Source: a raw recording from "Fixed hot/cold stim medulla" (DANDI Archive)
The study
Live larval zebrafish were imaged by two-photon microscopy while the water flowing past them was warmed and cooled. Optical planes through the hindbrain were recorded one after another, each during its own run of the same roughly 18 min temperature sequence. The study asks how neurons of the medulla represent hot and cold.

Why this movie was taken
It is one plane (index 8) of fish 73, 6 days old, nac -/-, Elavl3-H2B:GCaMP6s; it was not chosen for what it shows. The calcium indicator sits in neuronal nuclei, so each small spot is a nucleus that brightens when its neuron is active. The plane is aimed at the medulla; neighbouring regions may be in view. One grey panel, 0-1068 s, 171 frames, each a 6.3 s average, so fast events are blurred; 0.893 µm pixels, smoothed, fixed contrast, no motion or bleaching correction; focus can drift and fine speckle is noise. Approximate temperatures: about 25 °C at the start; cooling 36-84 s to 20; warming in steps 84-226 s to 32; cooling 311-422 s to 21, then 19 by 503 s; warming 503-553 s to 24 and 630-667 s to 30; cooling 740-817 s to 26 and 876-925 s to 20; warming 975-1017 s to 27; small changes to the end.

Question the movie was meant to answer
Does nuclear fluorescence in this plane change with water temperature, and if so where and when?

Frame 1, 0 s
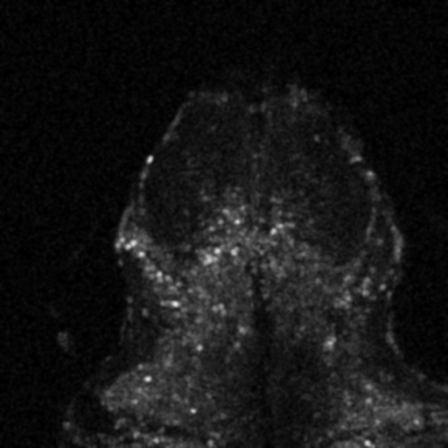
The brain of a living 6-day zebrafish larva is sampled here as a sheet of neuronal nuclei split by a dark midline. In larval zebrafish, trigeminal and other somatosensory neurons detect skin temperature and feed hindbrain circuits, where known cell types track absolute heat or cold, or its rate of change, and shape swimming. Firing admits calcium, some reaches the nucleus, and H2B-GCaMP6s there brightens and fades over seconds. Nuclei therefore report smoothed firing, while axons and dendrites stay dark. The temperature sequence should separate sustained heat- or cold-tuned cells from cells responding to change, and from swim-related or spontaneous activity.

The fish is now at about 25 °C, before the first cooling at 36 s, so this is a baseline. Most nuclei are dim, with scattered bright ones clustered on both sides of the midline beside two large nucleus-poor areas (probably neuropil or non-neuronal tissue), and along lateral bands. The brighter band on one side could reflect head tilt as easily as activity. One frame cannot tell firing from high indicator expression, and scan onset may itself excite neurons. Only changes that follow the water, ideally across repeated warming and cooling, will indicate thermal coding.

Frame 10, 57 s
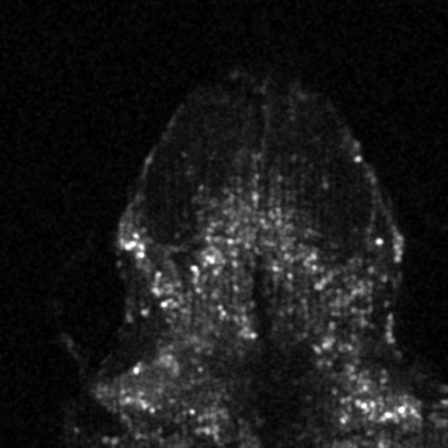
Cooling recruits a distributed set of hindbrain neurons on both sides of the midline. Average signal across the plane is flat from 13 to 19 s and creeps up about 9% by 31 s, before the water cools. It then climbs faster, reaching about 27% above its 19 s level at 57 s. The brightening nuclei lie in clusters beside the midline, in the lateral bands, and in the rostrolateral groups, where the tissue widens away from the spinal cord, most strongly on one side. Neighbouring nuclei stay dim and the two nucleus-poor areas do not brighten, so a uniform effect of cold on the indicator cannot be the explanation.

Cold-excited skin afferents probably drive these cells. H2B-GCaMP6s signals in larval zebrafish have been modelled with a decay of about 2 s (PMC7694941), so a climb over 20 s suggests growing firing rather than a slow reporter. Swim-related activity or arousal could contribute, and the creep before cooling shows that not all of the rise is thermal.

The plane shifted between 0 and 13 s, so 13 to 19 s is the better baseline. Because the water is still cooling, cold level and cooling rate cannot yet be separated.

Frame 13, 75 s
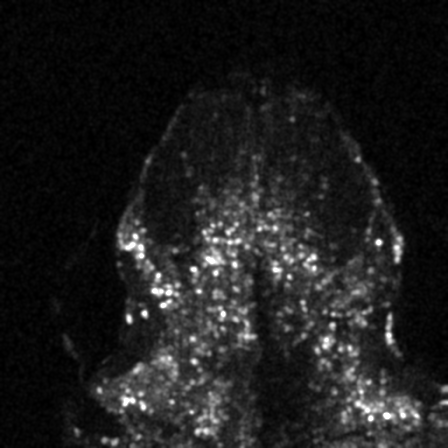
Cooling now drives the strongest hindbrain activity so far. Between 63 and 75 s the plane's average signal rises another 17%, to about 60% above its level before cooling. About three quarters of the nuclei bright at 63 s are still bright in place at 75 s. Others light up between them, in the caudal arc on both sides of the midline, in the medial hindbrain and in one lateral band. The nucleus-poor areas do not change, so growing cold-driven firing is the main explanation.

Movement through depth contributes less. One bright rostrolateral nucleus fades as others nearby emerge, and some of the head margin brightens again, so a slightly different layer may be sampled as cooling shifts the preparation. Single nuclei that appear abruptly are therefore weaker evidence than those that climb where they already lay, as in the paramedian clusters and lateral band.

Warming from 84 s tests this: cold-driven nuclei should fade in place as their input falls, whereas a shift in depth should exchange one set of nuclei for another without much changing the total signal.

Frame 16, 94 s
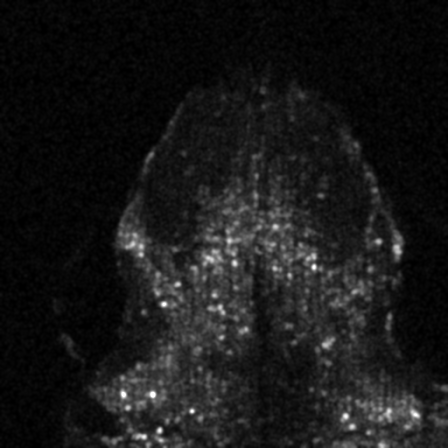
The hindbrain's cold-driven activity collapses as the water begins to warm. The average signal is still near its peak at 82 s, but its rise above the resting level falls to about half by 88 s and about a fifth by 94 s, on both sides of the midline. Warming starts at 84 s, so the loss begins within about one frame of the reversal. H2B-GCaMP6s in larval zebrafish has been modelled with a decay of about 2 s (PMC7694941), so nuclear calcium can clear this quickly once the cold drive falls. Many paramedian nuclei fade where they lie, as that predicts.

Some exchange of tissue is mixed in. In the rostrolateral group on one side, two isolated nuclei stand out as the earlier bright cluster disappears, a pair at the lateral edge nearly vanishes, and part of the head margin fades too. These details could reflect a small depth shift as the preparation warms, although the two isolated nuclei could also be newly active.

The loss fits neurons driven by falling temperature as well as neurons driven by cold, because both inputs end together here. A later hold in cold water can separate them.

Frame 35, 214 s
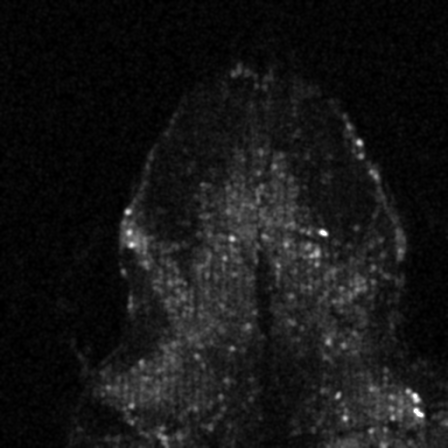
Warming towards 32 °C does not broadly recruit hindbrain neurons in this plane, but one nucleus follows the warming ramps closely. Lying lateral to the midline at the edge of a nucleus-poor area, it is dark to 151 s and lights up at 157-163 s as the water climbs to 29 °C. It stays bright to 182 s, fades to near background by 195 s on the 29 °C plateau, and is bright again at 214 s during the next ramp. The dimmer nuclei around it keep their pattern while it switches on and off, so depth is a poor explanation. A response to rising temperature fits better than steady heat coding.

Most other nuclei stay dim. The last of the cold-driven signal goes between 94 and 113 s, when the caudal outline and the column of nuclei beside the midline also change, so some depth shift is mixed in. Many medial nuclei fade a little more by 176 s; falling cold drive, bleaching or warmth-reduced indicator fluorescence could each contribute.

A small cluster just rostral to the warming-responsive nucleus brightens at 188-207 s but falls back at 214 s while the water still warms, so it is a weak heat candidate. The bright rostrolateral pair on that side persists throughout, suggesting sustained activity or high expression.

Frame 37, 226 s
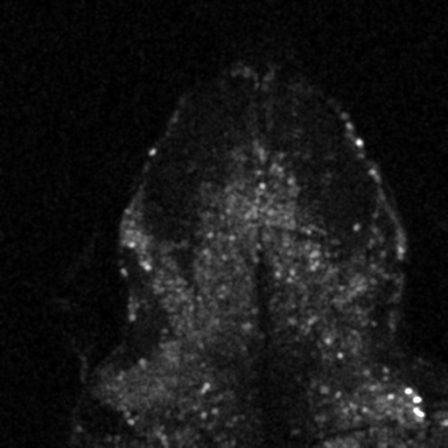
Many hindbrain neurons probably fire together near the 32 °C peak, with the fish moving at the same time. At 220 s medial nuclei shine on both sides of the midline and the plane's average signal jumps about 30%, whereas earlier drift through warm water changed it by only about a tenth. By 226 s roughly nine tenths of the jump is gone. With a decay of about 2 s, as used to model H2B-GCaMP6s in larval zebrafish (PMC7694941), calcium from a short burst could clear that fast. Heat can provoke swimming in larval zebrafish, so a struggle with motor-related firing is likely, though no tail movement is recorded here.

Movement is also visible: one of the rostrolateral pair drops out at 220 s and returns, a spot appears inside a nucleus-poor area, and spots along the head margin change. Individual nuclei in the flare cannot therefore be matched to those before it.

The warming-responsive nucleus is still bright at 220 s and dark at 226 s, just as the ramp ends and while the water is at its hottest. That supports a response to rising temperature rather than to heat itself. The small cluster rostral to it is near its earlier level at 226 s, so it gains no support as a heat cell.

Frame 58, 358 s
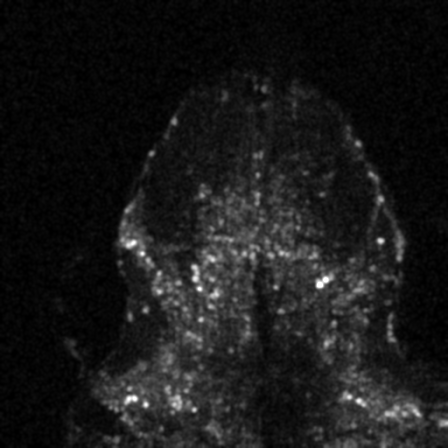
Cooling is again accompanied by rising activity in hindbrain neurons on both sides, and this time the case for real firing is stronger. While the water stays near 32 °C, medial nuclei remain dim. At 333 s, about 20 s into cooling, a compact pair on one side begins to brighten, and by 339 s it and a short column of lateral nuclei on the other side stand out. Both are bright at 358 s. The column was at most faintly visible before cooling, and the caudal outline barely changes by 339 s, so displacement alone is a poor explanation there.

If the water cools evenly, it is about 29 °C when the pair begins to respond and 27 °C at 358 s, above the starting temperature. These cells may therefore signal falling temperature rather than absolute cold, though cooling-evoked swimming remains possible. By 358 s the caudal outline and head margin have changed too, so the transverse row of nuclei that sharpens between the two sides may partly reflect depth.

No nucleus marks the hot plateau. The small heat-candidate cluster had largely faded by 251 s, and the nucleus that lit during the warming ramps stays dark through the steady heat.

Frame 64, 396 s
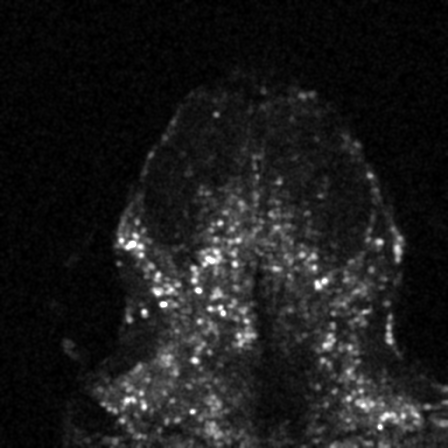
Hindbrain neurons become increasingly active as cooling continues, with the plane's average signal up about a fifth since 358 s. Which nuclei are bright changes too: between 371 and 383 s the transverse row breaks up, other nuclei sharpen, and the caudal outline and head margin change. New cells joining and a small depth shift both probably contribute. Depth alone should exchange nuclei without raising the total, since earlier drift in warm water changed the average by only about a tenth.

Recruitment is clearest in two groups on one side: a caudal paramedian cluster and a more rostral clump beside the midline. Both are faintly present at 358 s and climb in place over several frames to about 390 s, and the lateral band brightens with them. Growing or newly recruited firing would produce this.

The lateral column and contralateral pair persist throughout, but one nucleus of the pair dims as the water keeps cooling. These cells give no support for a signal that simply grows with cold; an adapting response to cooling suits them better. The stronger response on one side may reflect head tilt.

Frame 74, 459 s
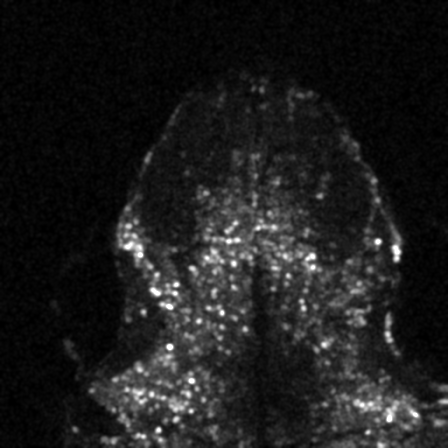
Hindbrain groups now part company: some lose their signal as cooling slows, while most of the population stays active in the cold. The average signal peaks near 408 s and still holds about four fifths of its rise at 459 s. The clump beside the midline weakens by 415 s and is mostly gone by 427 s. The lateral column and contralateral pair follow by about 440 s. Cooling slows about fourfold near 422 s, so neurons tuned to the rate of cooling, or adapting ones, would lose drive here. The caudal paramedian cluster, by contrast, declines only gradually, and the lateral band and transverse row stay bright, as a partly sustained cold signal would.

Slow movement through depth could explain some exchanges, because the clump starts fading before cooling is thought to slow, contralateral medial nuclei emerge and the caudal outline changes. The pattern shifts little from frame to frame, however, so there is no sign of an abrupt displacement.

An isolated rostrolateral nucleus appears by 440 s and brightens steadily to 459 s, with a second one nearby, and the rostrolateral group on that side sharpens. These could be late responders to prolonged or deep cold, or newly sampled cells.

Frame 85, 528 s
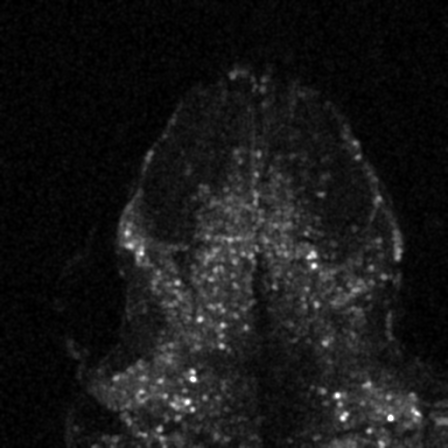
Much of the hindbrain's cold signal persists until the water warms, then collapses. From 459 to 503 s, as the water approaches 19 °C, many nuclei hold position and dim slowly, and the average signal still keeps about 60% of its rise at the end. A purely rate-sensitive population would have lost nearly all of it; a mixture of adapting and sustained cold cells fits better. After warming starts at 503 s the loss is fast: by 528 s only about a seventh remains, as nuclei on both sides and the lateral band dim. The caudal outline and head margin also change, so some depth shift is included.

A brief flare precedes the collapse. At 509-515 s nuclei flanking the caudal end of the midline gap and a rostrolateral clump brighten sharply while neighbours stay in place. The same clump and medial nuclei had brightened at 459-465 s in steadily cold water, so this is probably an intermittent burst, perhaps swim-related, rather than a response to warming.

The isolated rostrolateral nucleus peaks at 465-471 s, keeps about half its signal to 503 s and is lost by 521 s, so it remains a candidate for a cold-driven cell. A second nucleus nearby stays bright past 515 s.

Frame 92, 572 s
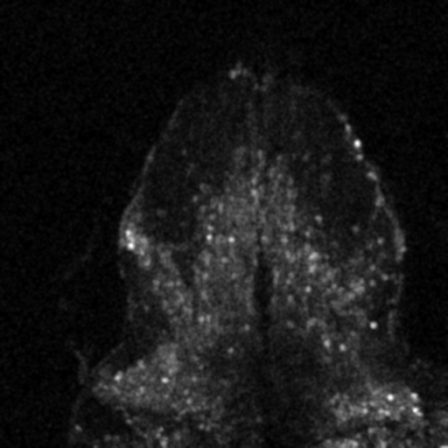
The hindbrain shows no broad recruitment as the water warms to 24 °C and holds there; the last bright rostrolateral nuclei lose their signal instead. On one side a pair and a clump stay bright to 534 s, weaken by 540 s and are largely gone by 553 s. One nucleus of the pair fades in place over about 20 s. H2B-GCaMP6s has been modelled with a decay of about 2 s in larval zebrafish (PMC7694941), so this suggests firing that winds down as the water warms rather than slow clearing. Other nuclei appear nearby by 553 s, so some exchange of depth is probably included.

Most medial nuclei dim gradually, then blur together at 572 s as the midline gap widens, and new lateral nuclei emerge on the other side. That late step is better explained by movement than by silencing.

A few cells come up as warming ends. Two nuclei at the medial edge of a nucleus-poor area brighten from 547 s, peak at 553-559 s and are gone by 572 s. A nucleus beside the midline gap is bright at 553 and 559 s but gone by 565 s. Brief firing after the warming or cells crossing the plane are both possible. Two nuclei in the transverse row stay visible from 534 s to 572 s while the row around them fades, suggesting ongoing activity or high indicator expression.

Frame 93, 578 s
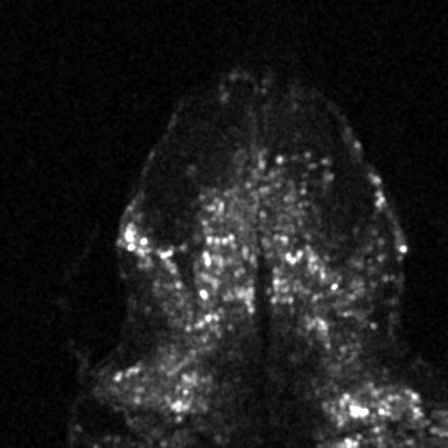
Many hindbrain neurons burst together within about one frame while the water is near 24.5 °C, with no obvious thermal trigger. The plane's average signal jumps 44%, with medial nuclei rising by more than half on both sides, alongside bands lateral to the midline gap and both rostrolateral groups. Drift through warm water changed this average by only about a tenth, so movement alone is unlikely to produce the flare. Spontaneous swimming or a struggle would explain both the bilateral firing and the motion, though no tail movement is recorded.

Displacement is clearly involved too: the midline gap narrows again, spots appear in a ring at the caudal tip of the nuclear column, head-margin spots change, and an isolated lateral nucleus dims. Some nuclei also look stretched sideways, suggesting motion during averaging. A few identifiable cells flare where they lie. One nucleus of the lateral column leaps in place while the rest of the column and the contralateral pair barely change, and the two persistent nuclei of the transverse row keep their places as neighbours between them light up.

The flare resembles those at 220 and 515 s, which again argues that the latter was not driven by warming. A fall in the total signal over the next frames would favour calcium; a lasting change of nuclei would favour displacement.

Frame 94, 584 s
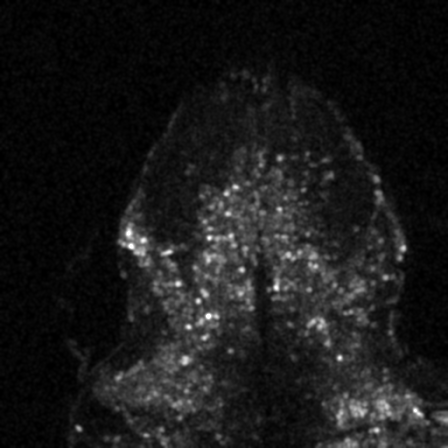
The hindbrain's burst is already subsiding, as expected of calcium clearing after a short bout of firing. The rise in average signal has halved within one frame, with the water still near 24.5 °C. Nuclear H2B-GCaMP6s in larval zebrafish has been modelled with a decay of about 2 s (PMC7694941), so this fall needs no displacement. The flaring nucleus of the lateral column dims by about two thirds in place. In the transverse row the two persistent nuclei hold their places while those between them dim without disappearing, and an arched clump on the other side fades in place.

Movement still confuses single cells. Many nuclei lateral to the midline gap and in both rostrolateral groups dim sharply or vanish while isolated nuclei appear elsewhere, including one rostrally on each side where little stood out before, and the ring at the caudal tip breaks up. Clearing calcium would not reveal new cells, so part of this is exchange of depth as the fish settles, though some of the new cells could be firing after the burst.

Nothing here follows temperature. A swim-related burst with accompanying motion explains the whole sequence best.

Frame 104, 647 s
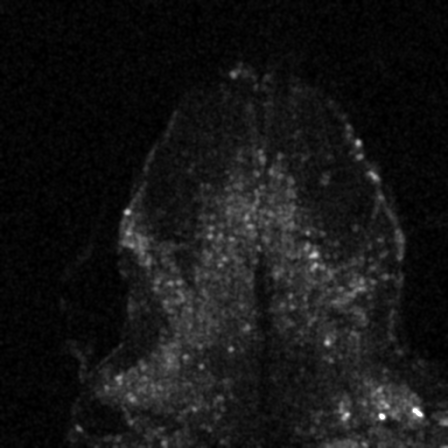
The hindbrain returns to a quiet state after the burst, and renewed warming from 630 s does not broadly recruit it. The average signal is back at its resting level by about 590 s, as nuclear calcium clearing over a few seconds would allow, and most bright medial and rostrolateral nuclei left at 584 s are dim or gone by 597 s. From 597 to 635 s the overall pattern is steadier, although single rostral nuclei come and go, as small movements through depth would cause.

At 635 and 647 s, about 5 and 17 s into warming, no bilateral flare appears, which further weakens the idea that warming onset drove the 515 s burst. The nucleus that lit during the early ramps towards 32 °C is still dark at 647 s, with the water near 27 °C. The two persistent transverse-row nuclei, still bright at 635 s, fade by 647 s while medial neighbours also dim. Warming could reduce their drive, but defocus or warmth-reduced indicator fluorescence is as plausible.

A small cluster lateral to the midline on the other side brightens by 628 s, before warming, then weakens by 647 s, so it is not a heat-responsive candidate.

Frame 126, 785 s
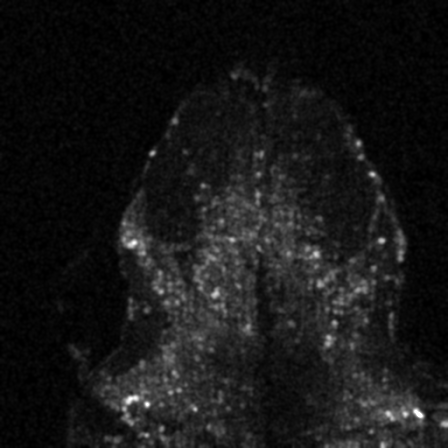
Hindbrain neurons again brighten on both sides as the water cools, the third cooling with this pattern, though the rise is still small. Through the approach to 30 °C and the hold there, medial nuclei stay mostly dim. A weak rise is visible by 760 s, about 20 s into cooling, and by 785 s it is stronger in the medial column, the lateral band and the opposite lateral group, while the average signal is up only about 5%. Nuclei bordering the medial column climb in place, as cooling-driven firing would produce. At about 28 °C, this again favours a response to falling temperature over absolute cold. Spots along the head margin and the caudal outline also shift by 785 s, so a new depth may explain part of it.

Warming had one clear responder. The nucleus at the edge of a nucleus-poor area that lit on both early ramps towards 32 °C switches on again at 660 s, as the water passes about 29 °C. It is fading by 679 s and dark by 685 s in steady 30 °C water, with its neighbours unchanged. Three separate ramps make it the best candidate for a neuron sensitive to warming.

Three rostrolateral nuclei on one side stand out by 672 s and persist to 716 s. Two fade by 741 s, around when cooling starts, making them weak heat-responsive candidates; the third remains bright during cooling, weakening its case.

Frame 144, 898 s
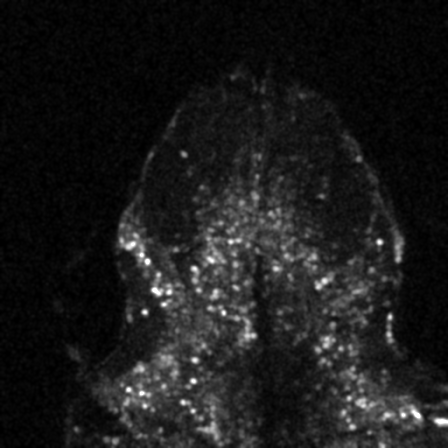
The same identifiable hindbrain neurons respond to two successive coolings and rest between them, the best evidence so far for sensitivity to falling temperature. From 798-804 s a short column of nuclei on one side and a compact pair on the other are bright, at the positions of the groups seen at 339-358 s. They dip at 817-823 s, rebound briefly at 829 s, then stay weak from 842 to 867 s while the water drifts slowly from about 25.5 to 24.5 °C. At 873 s, in the frame that spans the renewed cooling, both return in place to nearly full brightness. Near 25 °C in the long cooling from 32 °C these cells were bright, yet near 25 °C here they are dark, so temperature itself cannot be what they report. A steady cold signal should have persisted, though adaptation could also silence them.

By 898 s recruitment has spread to the lateral band, the clump beside the midline and both rostrolateral groups. Many of these nuclei climb where they were already faintly visible. Column and pair have slightly dimmed, so cells probably differ in timing.

Cooling-evoked swimming could drive some of this. Depth still matters for other cells: head-margin spots change between 861 and 880 s, and some rostral nuclei look newly sampled.

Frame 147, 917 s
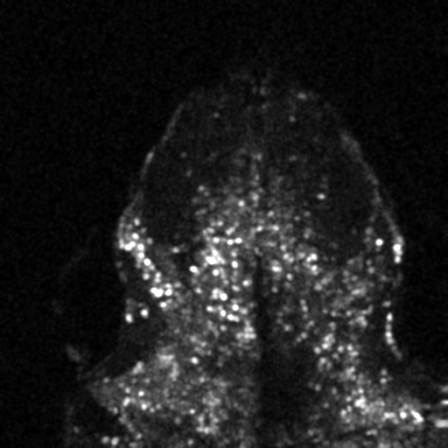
Hindbrain neurons now show a second wave of brightening late in cooling, as the first responders decline. The average signal rises another quarter between 898 and 917 s. The caudal paramedian cluster and nuclei between it and the clump beside the midline climb in place, and the lateral band strengthens, as growing cold-driven firing would produce. Meanwhile the contralateral pair fades and the rostral nuclei of the short column dim, though its caudal-most nucleus stays bright.

The same order appeared in the long cooling from 32 °C: column and pair first, paramedian cluster later. Early cells could sense the onset of cooling and adapt, while later ones need colder water or integrate the input for longer, probably near 22-24 °C both times.

By 911 s a second nucleus stands out beside an isolated lateral one, forming the lateral-edge pair that also shone at 75 s and near 408 s, at the end of each earlier deep cooling. Thermal drive or a movement that repeats with temperature could restore the same cells; the large rise in total signal favours drive, though several rostrolateral nuclei fade, so some exchange is likely. Once cooling stops at 925 s, rate-driven cells should fade in place, while cold-level cells should persist.

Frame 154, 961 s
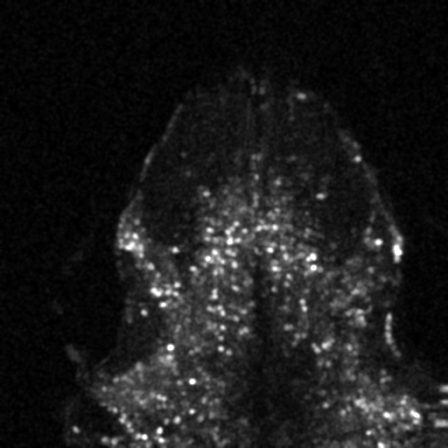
Hindbrain neurons lose part of their activity once cooling stops, but more than half of the population signal remains in the cold. The average changes little until 930 s and then declines steadily, with about 60% of its rise left at 961 s as the water drifts below 20 °C. In the caudal paramedian cluster and the clump beside the midline, many nuclei fade in place over several frames. The clump loses most of its signal, the cluster only part, and the transverse row stays bright. Since nuclear calcium should clear within seconds, a decline spread over 30 s suggests slowly adapting firing. Cells driven by falling temperature, adapting cold cells and sustained cold cells are therefore probably mixed, and each group shows roughly the persistence it had after the long cooling.

Two isolated rostrolateral nuclei emerge by about 949 s and brighten to 961 s. They lie where two nuclei came up during the previous cold hold, from about 440 s, so the delayed response repeats. Firing that needs prolonged or deep cold would explain it; the same movement repeated at the same temperature remains possible.

Depth again limits single cells: one of the pair at the lateral edge nearly vanishes between 930 and 949 s, and a new spot appears on the head margin.

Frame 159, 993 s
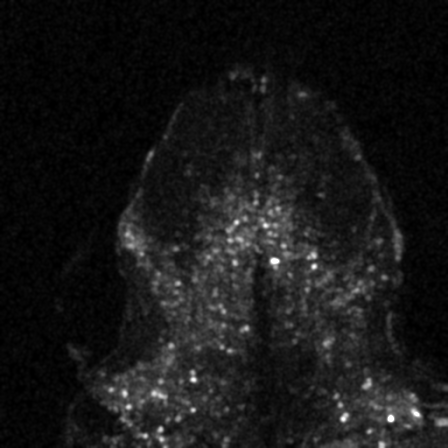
Hindbrain neurons on both sides lose their remaining cold signal once warming begins. At 974 s, after nearly 50 s near 20-19 °C, the average still keeps about half of its peak rise and is falling only slowly. It drops from 980 s, and by 993 s about a tenth is left. A loss that tracks the warming this closely indicates that part of the activity was sustained by cold rather than by cooling alone. Movement contributes to the details: the remaining nucleus at the lateral edge and parts of the head margin fade too, and the ring at the caudal tip sharpens.

Of the two isolated rostrolateral nuclei, one stays bright through the hold and fades in place from 986 s. It behaved similarly in the previous cold hold, rising late and disappearing on warming, which makes it the best candidate for a neuron signalling deep or prolonged cold. The other persists to 993 s with a neighbour beside it, and it was also bright early in this cooling, so it is less specific.

A few cells rise: rostrolateral nuclei opposite from 986 s, and by 993 s one beside the caudal end of the midline gap, where a weaker nucleus already lay. Warming-onset firing, a spontaneous burst or new depth could each explain these.

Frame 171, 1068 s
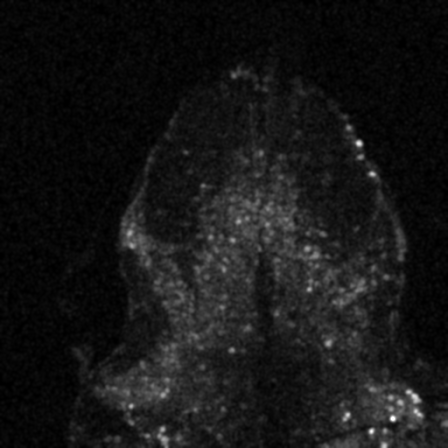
Hindbrain activity stays low overall as the water warms to 27 °C, with a few neurons becoming bright late rather than broad recruitment. The cold signal is gone by 1005 s. The nucleus beside the caudal end of the midline gap fades in place until 1018 s and is hard to find by 1030 s, as the end of a brief warming-onset burst would produce, though defocus could too.

By 1012-1018 s a short row of nuclei emerges at the medial edge of a nucleus-poor area on one side. It peaks at about 1037 s and nearly vanishes at 1068 s. Nuclei at the same places were bright at 553-559 s, at the end of the other slow warming out of the cold, so a response to that transition is possible. A caudomedial nucleus and nearby paramedian cells follow a similar course, however, and new head-margin spots and a shared final loss, as rostrolateral nuclei reappear, leave a depth shift as an equal explanation. The nucleus that lit on the ramps to 29-32 °C stays dark here, as the water goes no higher than about 27 °C.

Across the run, nuclear fluorescence rises bilaterally with cooling. Some cells follow the fall in temperature, and more than half of the population signal lasts into the cold holds. Sustained heat coding is not established; one nucleus follows warming ramps.

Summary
In larval zebrafish, skin thermosensory neurons feed hindbrain circuits that can track temperature or its rate of change and shape swimming. Firing raises nuclear calcium, which H2B-GCaMP6s reports as a brightening that fades within seconds. Here, hindbrain nuclei brightened on both sides during every cooling. Average signal reached about 1.6 times its resting level at 75, 408 and 924 s, when the water was near 20-22 °C, and was a few per cent up by 785 s in the shallower cooling. Warming from 84, 503 and 975 s abolished it within about 25 s. In the two long cold holds the signal declined slowly, keeping about 60% of its rise at 484-503 s and again at 961 s. A short lateral column and a contralateral pair behaved differently. They lit early in cooling, went dark by 842-867 s as the water drifted near 25 °C, and returned in place at 873 s as cooling resumed. Heating recruited no broad population, but one nucleus lit on three warming ramps (157-182, 201-220 and 660-679 s). Bilateral flares at 220 and 578 s, and a more local one at 509-515 s, had no consistent thermal trigger; they were probably swim-related bursts with movement. Small depth shifts exchanged some nuclei throughout.

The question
Yes, mainly with cold. Nuclear fluorescence rises during cooling in the medial column, lateral bands, paramedian groups and rostrolateral groups on both sides, and falls with warming. Nucleus-poor areas stay nearly unchanged, and the same cold-locked rise appears in four other recordings, from this fish and two others, so focus or indicator temperature is not the main cause. Cells differ in timing. The column and pair follow falling temperature, being bright near 25 °C during cooling but dark near 25 °C during slow drift, though adaptation could contribute. Most others peak as cooling ends and are partly sustained, so cold level matters too. Sustained heat coding is not established. Depth shifts and unrecorded swimming limit the assignment of single neurons and amplitudes.

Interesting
1. Cold responses run from transient to sustained: column and pair first, paramedian cluster later, and a slowly declining population through the holds. Nuclei that persisted in one hold tended to persist in the other. This could reflect adapting onset cells feeding slower integrators, or different cold thresholds. Confidence is moderate. Several cooling rates, starting temperatures and longer holds, with depth tracked, would separate these.

2. One nucleus at the edge of a nucleus-poor area lit on the ramps from 24 to 29, 29 to 32 and 25 to 30 °C. It was dark in steady 31-32 °C water and during warming from 19 °C to 24 or 27 °C, while its neighbours held their pattern. It may report warming above about 27 °C. Confidence is moderate for this cell and low for any population. Ramps of different rate and starting temperature would test it.

3. One isolated rostrolateral nucleus brightened late in both long cold holds (from about 440 and 949 s) and was lost on warming, but stayed dim in the first, brief cooling. It could signal deep or prolonged cold. Confidence is low to moderate, because the same depth could recur at the same temperature. Long holds at several cold temperatures, with a structural marker, would test it.

